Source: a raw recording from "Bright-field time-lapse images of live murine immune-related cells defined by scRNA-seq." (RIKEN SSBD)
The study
The depositors filmed single live mouse cells, then isolated them with an automated cell picker and profiled them by single-cell RNA sequencing, which gave each cell its type. One set covers three cell lines (T cell, leukemia, hematopoietic progenitor), apparently imaged as a mixture (inferred from the file name); the other covers primary blood CD4+ T, CD8+ T and B cells.

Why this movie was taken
It is one of many recordings in a collection pairing live images with sequencing-defined cell types, and was not chosen for a particular event. This cell was typed as the leukemia line. No treatment or control is recorded; medium, temperature and substrate are unknown. Greyscale bright field, 20x objective, one focal plane: brightness is optical contrast and depends on focus, not a reporter. 30 frames, 1 min apart, 0 to 29 min. The field is a 32 x 32 µm crop, enlarged 4x to 0.08 µm per pixel, with fixed contrast. The crop appears to be re-centred on the cell in each frame (inferred), so travel across the dish cannot be read from its position. Any other cell in view is of unknown type.

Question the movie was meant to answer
No specific question is stated; what do the cell's shape, outline and internal texture look like over 29 min, and do they change?

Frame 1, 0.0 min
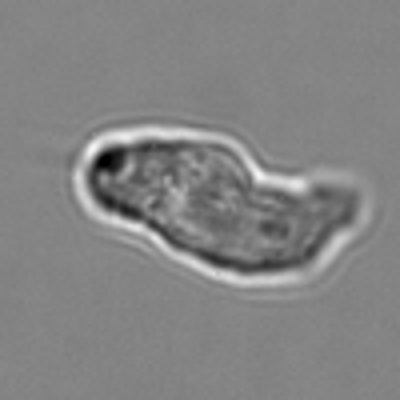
This mouse leukemia cell is polarised and spread out, not resting as a sphere, which implies an actively organised cortex and probably some grip on the substrate. It is about 22 µm long and 8 to 9 µm across its thicker body, far from the round shape that cortical tension gives a suspended blood cell. In migrating leukocytes generally, branched actin assembly pushes a thin front outward while myosin II contracts the rear, and the stiff nucleus has to be carried along between them.

The two ends already differ. One narrows beyond a shoulder into a broad extension whose tip has a fainter edge, as expected of thinner cytoplasm, so it is probably the protruding front. The other is blunt and thick-edged and holds a compact, strongly refracting body, perhaps a lipid droplet, a dense vacuole or ingested debris; it may be the rear. The curved contour inside the shoulder could be the nuclear margin, with the granular cytoplasm behind it containing vesicles and mitochondria that cannot be told apart without labels.

The outline is continuous and free of blebs, so nothing suggests dying. The recording asks how stable this shape and texture are over 29 min; a single frame cannot establish movement or its direction.

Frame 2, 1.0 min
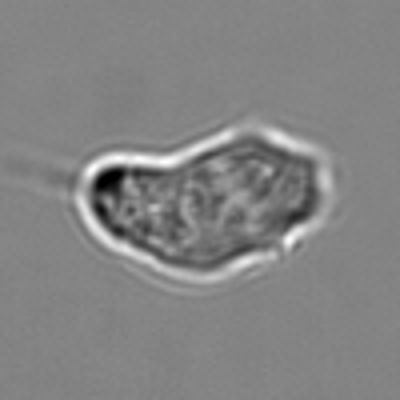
The leukemia cell is crawling toward its narrow end: within one minute its centre has advanced 6 to 7 µm against the fixed background. The rear moved about 8 µm and the leading margin about 5 µm, so the cell has also shortened by about 3 µm. This confirms the narrow end as the front and the blunt end as the rear. The narrow extension has become a broad, angular lobe as cytoplasm caught up with it. Probably actin assembly keeps extending the front while actomyosin draws in the rear, perhaps carrying the nucleus forward.

The indentation on one flank now lies much nearer the rear, yet it has stayed within about 0.5 µm of its former place along the path. The cell has therefore probably advanced past a fixed constriction, although one-minute sampling cannot exclude a new one forming at the same spot.

The dense body stays at the rear, where a faint streak now trails more clearly back along the path, probably a retraction fibre or an out-of-focus tail. The curved contour proposed as the nuclear margin cannot be followed, so that identification remains weak.

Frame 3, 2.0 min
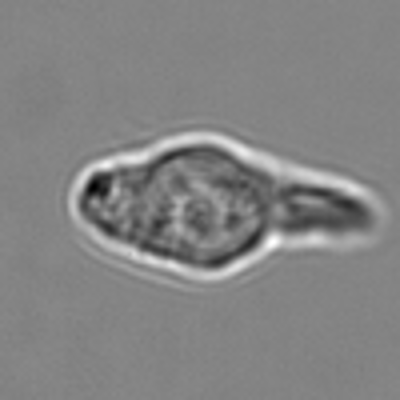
The leukemia cell keeps crawling and has thrown its front forward by about 11 µm in one minute, with a new pseudopod leading. The rear advanced about 6 µm in the same time, so the cell lengthened by about 4 µm, to roughly 24 µm. The pseudopod is some 8 µm long but only about 4 µm wide, and it lies wholly ahead of the margin reached a minute ago. Its sharp neck is therefore a new constriction, not the small notch that flanked the earlier lobe, and the thick body now covers the ground that lobe held.

The pseudopod lacks the granular texture of the body, so fluid cytoplasm has probably entered ahead of the organelles. Actin assembly at the tip could drive this, as could contraction forcing cytoplasm through a weak spot in the cortex; the finger-like shape slightly favours actin. Its soft edges may mean that it is thin or lifted out of focus.

Behind the neck the body has rounded up, perhaps around a nucleus too bulky to follow yet. The dense body remains at the rear, where the faint tail is no longer visible, either retracted, detached or out of focus.

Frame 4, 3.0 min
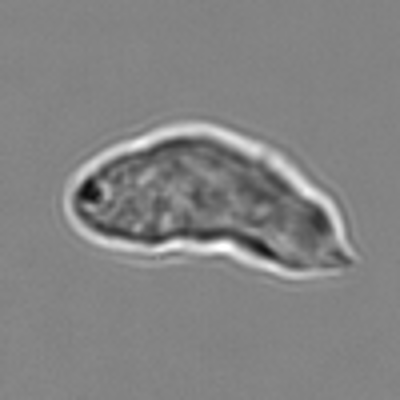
The leukemia cell has moved forward by about another 8 µm, with front and rear advancing almost equally, so its length hardly changed. The ground held by the narrow pseudopod a minute ago is now occupied by the thick body, and the present lobe, about 6 µm across, lies mostly beyond the old tip. This is forward travel more than a refilling of the cell in place: cytoplasm, perhaps with part of the deformable nucleus, has probably flowed into the pseudopod as its neck relaxed, while the leading margin went on extending. Granular texture now runs past the former neck's site, leaving only the far end smoother, but no nuclear margin can be followed.

The lobe has bent to one side, making that flank concave, and its edges are sharper, perhaps because it has settled into focus. It ends in a short point, which could be an actin-rich protrusion or an adhesive tether left as part of the margin retracted. The opposite end stays blunt, keeps its dense body and has been carried forward at the pace of the front, as expected of a rear that releases and retracts in step.

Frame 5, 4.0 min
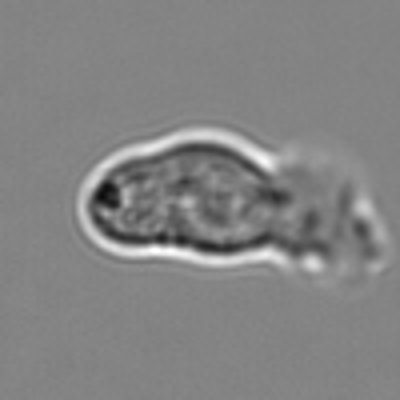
The leukemia cell, still crawling, has spread a thin sheet, probably a lamellipodium, over new ground ahead of its earlier tip. This veil is about 9 µm long and 12 µm across, wider than the body behind it, and starts about where the pointed lobe ended a minute ago. It lacks the strong refractile rim, as expected of a flattened layer, and its dark and bright patches near the outer margin may be ruffles or folds. In migrating leukocytes, Arp2/3-branched actin builds such sheets. Lifting out of focus could blur the front too, but would not readily explain its fanning out.

The leading margin advanced about 7 to 8 µm and the rear about 6 µm, so the thick body has moved up into the ground of the former lobe while the sheet extended beyond it. The thicker body bulges around a smoother, rounded region bordered by a partial pale arc, a plausible nucleus just behind the sheet. Granular cytoplasm and the dense body lie behind a shallow waist, giving the cell a clear front-to-rear order.

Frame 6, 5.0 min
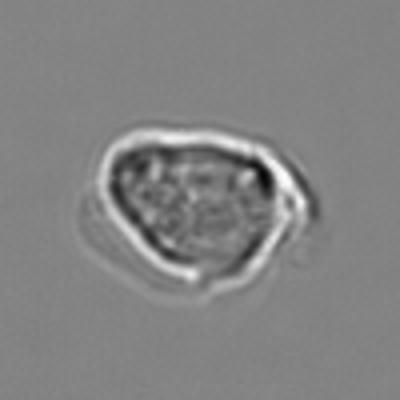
The leukemia cell has surged forward onto its own front sheet and rounded up. The rear advanced about 11 to 12 µm in this minute, its largest step so far, while the leading margin gained only about 4 to 5 µm. The thick body, now about 16 by 12 µm, therefore occupies the ground the sheet covered a minute ago. The shortening comes mainly from the rear catching up and not from a front pulled back, probably as adhesions at the rear let go and actomyosin contraction gathered the cytoplasm forward. A small, folded-looking cap remains at the front, perhaps the sheet's outer part crumpled or overrun.

A different thin veil, about 2 µm wide, now skirts the flank near the rear. It could be a thin attached margin exposed as the body moved ahead, or a new lamellipodium; the forward surge favours the first.

The dense body can no longer be placed securely. The darkest patch now lies near the front, with a smaller one near the rear; movement, turning or a membrane fold could explain this. Coarser granules still lie toward the rear and smoother contents toward the front, which argues weakly against a full turn.

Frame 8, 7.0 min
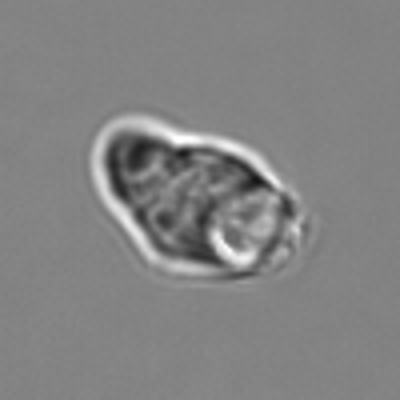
The leukemia cell has almost stopped crawling, although it goes on protruding from the same front. Its rear now advances only about 1.5 µm per minute, against 6 to 12 µm in each of the first five minutes. By 6 min the veil along the rear was gone, and the cell had lengthened to about 20 to 22 µm by sending out a pointed lobe and a thin, textured sheet side by side, divided by a sharp cleft. Within another minute both were lost as separate processes, leaving a rounded compartment about 6 µm across with a ruffled fringe beyond it. The front thus still extends, but the body no longer follows; poor grip at the front or a rear that no longer releases could explain this.

The bright crescent on the compartment's inner edge lies near the former cleft. The sheet has probably folded back over the body, or ruffles have curled into a cup that might close as a macropinosome; a vacuole is possible. Such rapid appearance argues against a newly exposed nucleus.

A dark body persists at the blunt rear, so the darkest patch near the front at 5 min was probably a transient fold. Coarser internal texture may reflect a thicker cell or changed focus.

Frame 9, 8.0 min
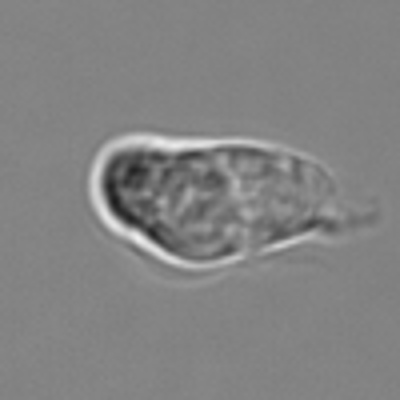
The leukemia cell has opened its rounded front compartment into a broad, tapering lobe about 7 µm long, so the body is again elongated, at about 20 µm. The compartment and its bright crescent vanished within a minute. This fits a folded sheet or open ruffle cup spreading back out better than a lasting vacuole; a closed macropinosome now seems less likely, though it could have collapsed or left focus.

The lobe has finer, paler texture and a thinner rim than the rear, so it is probably flatter, with cytoplasm spreading into it behind new actin assembly. An irregular pale band separates it from the thicker body and meets a break in the rim on one flank, perhaps marking a step in thickness or a remnant of the fold. A rounded region just behind it might be the nucleus.

A faint projection about 4 µm long extends from the tip, either a ruffle or narrow protrusion, or a strand left by retraction. The dark body stays at the blunt rear, supporting a persistent polarity through these rapid front changes.

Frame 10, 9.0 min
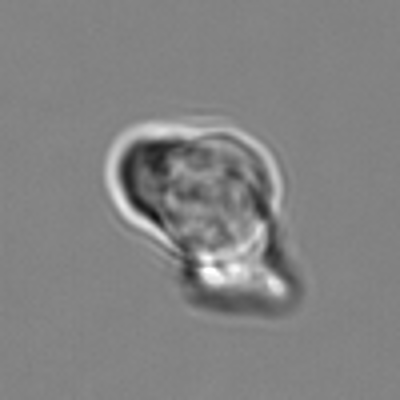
The leukemia cell has pulled its tapering lobe back into a rounded body, about 14 by 11 µm, and now carries a squat, folded cap roughly 10 µm wide and 5 µm deep on one side of the old front. The front has therefore turned sharply within a minute, while the blunt rear keeps its thick rim and dark body. Actin assembly may have shifted to that side, or the lobe may have lost its grip and folded over; the rim break and tip projection at 8 min lay on the same flank, but neither can be traced into the cap.

The cap's intense patches and dark, blurred margin suggest a thick ruffle curled up out of focus, not a flat lamellipodium. A pale arc marks its boundary with a rounded, mottled region about 9 µm across, which could be the nucleus. A similar crescent vanished between 7 and 8 min, so this may be only another membrane fold.

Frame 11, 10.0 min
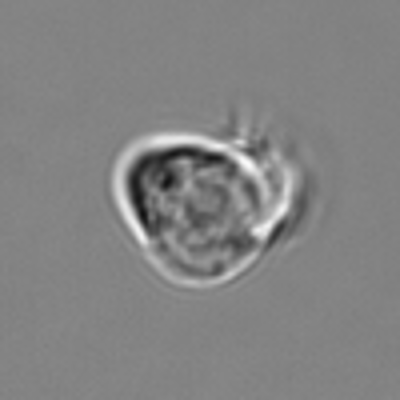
The leukemia cell has withdrawn its folded cap and moved its ruffling roughly a quarter of the way around its margin, within one minute. The body has rounded to about 14 by 12 µm, and a smooth, thin-rimmed cortex now covers the side where the cap stood. The dark body and thick-edged rear keep their place, which argues against the whole cell having turned. More likely, actin assembly stopped at the cap and began at a new site, although a travelling ruffle is possible at this sampling.

The new process is a thin, textured fringe about 3 to 4 µm deep, with faint streaks about 2 µm long at one corner, perhaps microspikes or retraction strands. A bright arc again marks its base, probably the body's edge seen where the fringe overlaps it, so the similar arc at 9 min is better read as a fold than a nuclear margin. Smoother, partly concentric contours near the cell's centre could belong to the nucleus, but remain unproven.

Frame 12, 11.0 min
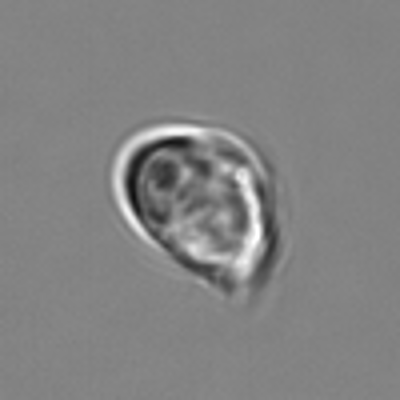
The leukemia cell has pulled in its ruffled fringe and tapered toward a point, becoming a teardrop about 15 µm long and 11 µm wide. The point stands within about 1 to 2 µm of where the 9 min cap stood, so activity has swung back roughly a quarter-turn to that earlier site. The blunt rear keeps its thick rim in the same place. A front that switches between two sites while the rear stays put suggests that contractile cortex confines actin assembly to one side without fixing its exact site; remnants of the cap might also have favoured regrowth there.

The fringe's streaks are gone, and a smooth, thin-rimmed margin covers much of its base; the fringe probably folded down or merged into the body. A bright band about 8 µm long now runs inside a dark, blurred margin toward the tip, consistent with a fold or the thick body's edge beneath an overlapping veil. The rimless tip may be a new protrusion or a strand left by retraction.

The dark body looks broader and softer, and other dark patches have appeared, probably through a focus change or slight roll, so growth cannot be inferred.

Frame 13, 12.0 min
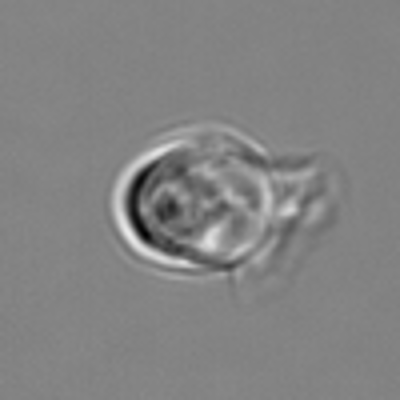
The leukemia cell has spread a thin sheet from its front again, reaching about 6 µm beyond the body and fanning roughly 12 µm along it. The teardrop's point is gone and the thick body has rounded to about 12.5 by 12 µm. The intense band at 11 min has given way to a thin, smooth arc with the textured veil outside it, which fits a folded ruffle that opened out, probably with new actin assembly. The sheet's bright patches suggest it is still ruffled, and a fine line about 2.5 µm long at its corner may be its edge or a retraction fibre.

The front has swung by roughly 40 degrees, and the thickest shading of the rear rim has swung in the same sense. The rear margin itself has not moved by more than about 0.5 µm since 9 min, however, and the dark body has shifted by only about 1 µm. The axis therefore pivots about a held rear, perhaps an adhesion at that end, instead of front and rear both relocating. The arc could be the nuclear margin, but the edge of the thick body is more likely.

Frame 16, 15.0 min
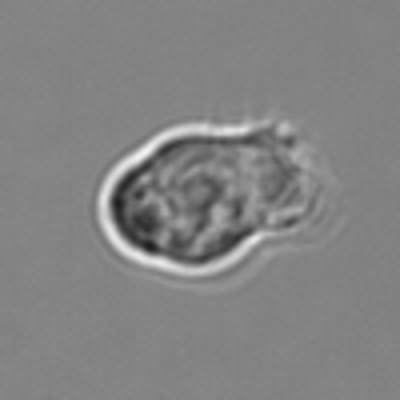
The leukemia cell has gone through another cycle of splitting, concentrating and rebroadening its front. By 13 min the sheet had become two processes divided by a V-shaped cleft, while the rear narrowed to about 8 µm. At 14 min only one squat, ruffled knob remained, about 9 by 5 µm, on one side of the front, and a smooth thick rim had sealed the rest. Now the knob has given way to a broad lobe about 8 µm wide, and the rear has widened again. Competing actin-rich protrusions, one winning, would explain this, with rear squeezing and relaxation moving cytoplasm forward and back; merging of the two is also possible.

Faint spikes 1 to 2 µm long beside the knob's former site are probably retraction fibres, or perhaps microspikes.

The dark body stays at the rear throughout. A smooth, rounded region ahead of it at 14 min, about 9 µm across, is the best nuclear candidate so far; curved contours cross it now, perhaps nuclear folds or a different focus.

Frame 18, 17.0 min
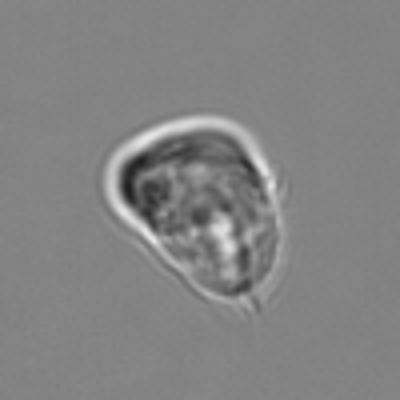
The leukemia cell has given up its broad front and repolarised toward one flank. By 16 min the lobe had collapsed into a dark, pointed beak about 2 to 3 µm long, leaving a rounded body about 12 µm across. Contraction and loss of grip could explain this, with the beak as a folded or still-tethered remnant. Within another minute the beak was gone, and a thin-rimmed lobe had formed roughly a quarter-turn away, with faint whiskers left on the flank near the old front.

The shading of the thick rear rim turned in the same rotational sense, by roughly 65 degrees, but the rear margin itself kept its place to within about 0.2 µm and the dark body moved by little more than 1 µm. The cell has therefore again pivoted about a held rear; a rear that had followed the front to a new site would have moved. A passive roll might contribute, but would not readily make the thinner lobe.

A bright streak about 5 µm long beside a dark line runs toward the lobe's tip, probably a membrane fold; short tip spikes may be microspikes or retraction fibres. The 14 min nuclear candidate cannot be followed.

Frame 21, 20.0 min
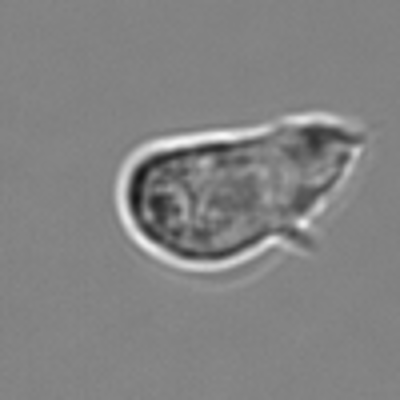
The leukemia cell has abandoned the flank front formed at 17 min and returned its protrusion close to the earlier front. By 18 min a neck had pinched that flank lobe, and a smooth, granule-free dome had bulged on the opposite side. Contraction may have forced fluid into a bleb there, though a thin lamella is possible. A minute later both were gone, leaving a rounded body about 12 to 13 µm across and a thin, forked process some 6 to 7 µm long near the old whiskers, probably a folded sheet. By 20 min a broad, folded lobe occupied that side, and the cell had lengthened to about 20 µm. Actin assembly probably reopened the site while cytoplasm flowed in.

The thick rear rim stayed on much the same side, so the 17 min turn was transient. A spike about 3 µm long at the lobe's base may be a retraction fibre. A pale curve now partly encloses the dark body, consistent with a vacuole, but the body's position was ambiguous at 18 and 19 min.

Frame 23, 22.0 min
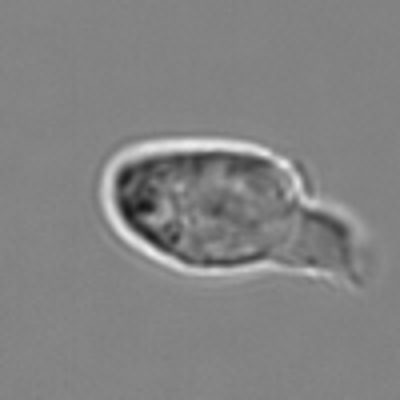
The leukemia cell has again drawn in a broad front and concentrated protrusion at one side of the same end. By 21 min the folded lobe had given way to a tapered front with a faint veil about 4 µm beyond the thick body, and fine strands lay along the flank where the spike stood. Within another minute a clear process about 5 µm long and wide occupied that flank, while a smooth, thick rim closed the opposite corner. The veil has probably gathered there as actin assembly stopped elsewhere.

The process holds almost no granules, and a pale arc marks its base, so organelles have not entered. Its angular, pointed outline fits a thin lamella better than a pressure-driven bleb.

The dark body is compact and close to the rear cortex again, beside coarse granules, but the curve around it at 20 min did not persist, weakening the vacuole reading. Finer contents ahead, with a small dark spot, could be a nucleus with a nucleolus, though no complete margin shows.

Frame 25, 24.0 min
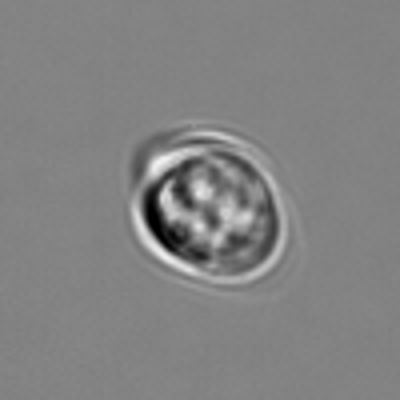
The leukemia cell has lost its front and contracted into its most compact form so far. By 23 min the clear process had collapsed into a faint, wrinkled veil and thin streaks, while the body shortened to about 15 by 11 µm, with bright folds at the veil's base. A minute later the old front was sealed by a smooth rim, and the whole cell measured about 13 by 11 µm. The front margin fell back by about 8 µm over these two minutes, whereas the rear margin stayed within about 1 µm of its place. The cell has therefore drawn in toward a held rear, which fits actomyosin contraction with grip lost at the front but kept at the rear.

A thin, partly blurred flap about 2 µm deep now caps the flank beside the old rear. It resembles the veil at 5 min, which vanished within a minute, so repolarisation is possible but unproven; folded surplus membrane would also fit.

The coarser texture and extra edge rings probably reflect a thicker cell, perhaps lifted from focus, rather than new organelles. A dark band lines the old rear cortex, but neither the dense body nor the 22 min nuclear candidate can be followed. No blebs suggest dying.

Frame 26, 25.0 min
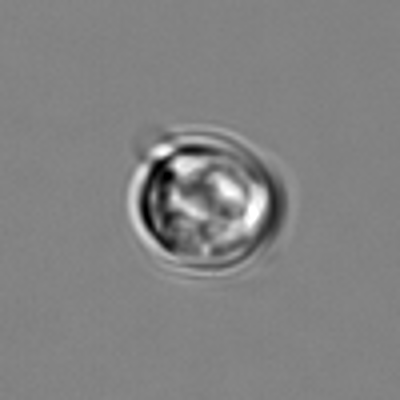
The leukemia cell stays contracted, at about 12 by 11 µm, and has withdrawn most of the flap that capped the flank beside its old rear. Only a faint nub about 2 µm across remains, with a bright spot at its base, and a smoother margin has closed over the rest. A new front has therefore not become established there; the flap was more likely surplus membrane folding away, or a protrusion that failed against high cortical tension.

On the side nearer the old front, the sharp rim has given way to a soft, dark crescent about 1 µm deep, backed by a bright band. This may be a ruffle starting to form, but tilting or lifting of the rounded cell could also produce it.

A compact dark spot about 1 µm wide now lies inside the cortex near the nub and could be the dense body, though its path is lost. Curved contours in the half nearer the old front might belong to the nucleus or to overlying folds.

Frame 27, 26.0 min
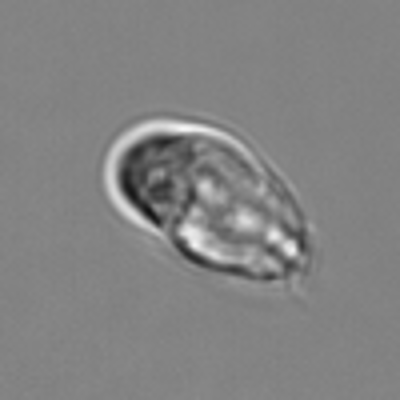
The leukemia cell has ended its contracted phase and re-extended within a minute, stretching from about 12 by 11 µm to roughly 17 by 9 µm. One end, on the side where the nub stood, is smooth and blunt with a thick rim, and its margin lies within about 0.5 µm of where the rear stood before the rounding. The other tapers to a ragged, folded tip with strands 1 to 2 µm long, and only this end moved outward. The old rear has therefore survived the rounding, while the old front half has protruded again; this also makes the soft crescent at 25 min more likely an early ruffle than a tilt. Reversed polarity, with the strands as trailing fibres, is now unlikely.

A notch on one flank meets a curved dark line across the body, marking off a compartment about 6 µm long behind the blunt end. It may be a contractile constriction or a membrane fold. The compartment contains texture, so it is unlikely to be a fresh, organelle-free bleb, and its diffuse dark patch lies within about 1 µm of the dense body's place at 22 min, so it is probably that body; part of the nucleus is possible. Such quick re-elongation shows that the rounding was reversible.

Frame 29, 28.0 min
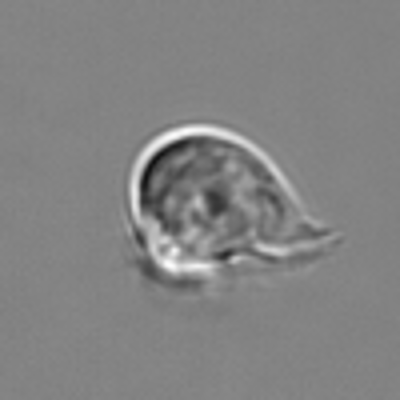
The leukemia cell has shortened and rounded its body while its ragged tip narrowed into a tail. By 27 min the tip had become a narrow prong about 3 µm long beside a cleft, and a minute later the body was about 12 µm deep, drawing out along one edge into a thin point. The outermost point stayed at nearly the same distance from the blunt end throughout, and the blunt margin kept its place. The old front therefore probably failed but remained tethered at its tip as cortical contraction gathered the cytoplasm behind it, much like the 16 min beak. A tail trailing behind a reversed cell is unlikely, since the cell did not travel away from it.

Along the notched flank, the cell's bright inner band and dark, blurred margin thickened by 27 min, then lay closer to the blunt end at 28 min. Ruffling may have shifted there, though tilting or lifting could give the same contrast.

The compartment line from 26 min is gone, so it was a transient constriction or fold. A dark spot now sits near the cell's centre; it could be the earlier patch carried inward, the dense body or a nucleolus, but no nuclear margin surrounds it.

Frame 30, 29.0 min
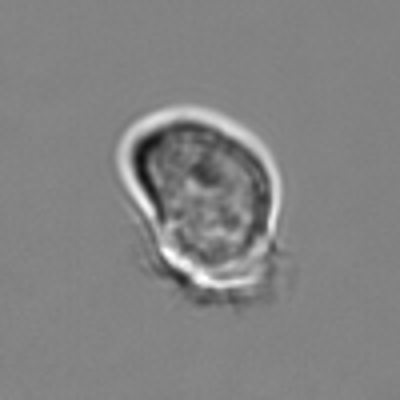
The leukemia cell has withdrawn its thin tail and re-formed around the ruffled flank, which now makes up one whole end of a body about 16 by 11 µm. A smooth, thick rim has sealed the tail's site within a minute, so the tail was probably a failing front or tether pulled in by cortical contraction. A bright, folded band about 8 µm long with a dark, blurred fringe and faint spikes lines the ruffled end, while a broad, smooth cortex covers the opposite end. This fits actin ruffling better than the tilt I considered at 28 min, although the wider rim suggests some change in focus. The axis is turned from the one at 26 min but not new: the ruffled end lies within about 3 µm of the sites of the 9 and 18 min fronts.

The central dark spot persists, now nearer the smooth end, with finer texture around it. It could be a nucleolus or the dense body; the curved lines beneath the rim may be optical edge rings rather than nuclear envelope.

After crawling about 36 µm in the first five minutes, the cell has extended, folded and rounded almost on the spot. The rear margin is still within about 1 µm of its place at 8 to 28 min, so a restless front without rear movement brings little travel.

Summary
This leukemia cell first crawls, then stalls with its rear held in place. Measured against the fixed background, it travelled about 36 µm in the first 5 min, roughly 7 µm per minute, toward its narrow end. Pseudopods and a thin sheet led (2 to 4 min); at 5 min the rear surged forward onto the ground the sheet had covered. Travel slowed between 5 and 8 min and then nearly ceased. From 8 to 29 min the blunt, thick-rimmed rear stayed within about 1 µm of one place while the front kept protruding, folding, splitting and swinging to either side, often within a minute. At 24 to 25 min the front was lost and the cell drew in to about 12 by 11 µm toward its rear; it re-extended at 26 min and ended with a ruffled end at 29 min, close to where fronts stood at 9 and 18 min. Actin assembly probably builds the fronts and actomyosin contraction draws them back; neither was labelled.

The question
The movie answers the shape question clearly. The cell is elongated while crawling (0 to 4 min), then alternates between elongated (22 min), teardrop (11 min) and compact forms (24 to 25 min). Its outlined area is about a fifth smaller, on average, after 5 min. The outline is smooth and thick-rimmed at the rear, and thin, ragged or folded at the front.

It answers the texture question only partly. Coarse granules and a dense body often lie toward the rear and finer contents ahead (2, 4, 22 min), and the front process can be nearly free of granules (22 min). In dendritic cells, lysosomes gather at the uropod (PMC8184920), but here the body is unidentified. Texture coarsens when the cell rounds, but thickness and focus change too. No nucleus was identified with confidence. Two other cells of this line differ, one staying rounded and one changing shape, so one cell cannot typify the line.

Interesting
First, why did crawling stop? The front went on protruding while the rear stopped advancing, so a rear adhesion that no longer releases is my leading guess; loss of grip or drive at the front, or a stop signal, could also do it. In T cells on ICAM-1, blocking calpain leaves the trailing edge attached and slows migration (PMC2994845). I am confident of the stall and held rear, not of the cause. Interference reflection of the rear, with an integrin-blocking antibody added after the stall, would test it.

Second, the rear outlasts the fronts, even through rounding. In neutrophil-like cells, myosin II makes a strong rear refractory to new front signals (PMC8595366); a simple anchor could look the same here. Myosin II and F-actin reporters every few seconds, with and without a ROCK inhibitor, would help separate them.

Third, bright crescents and cups form and vanish at the front (7, 9, 11, 29 min). They could be ruffles that fold back, some perhaps closing as macropinosomes. Folding is likely; uptake is unproven, since the 7 min compartment reopened by 8 min. Fluorescent dextran uptake with z-stacks would separate these.

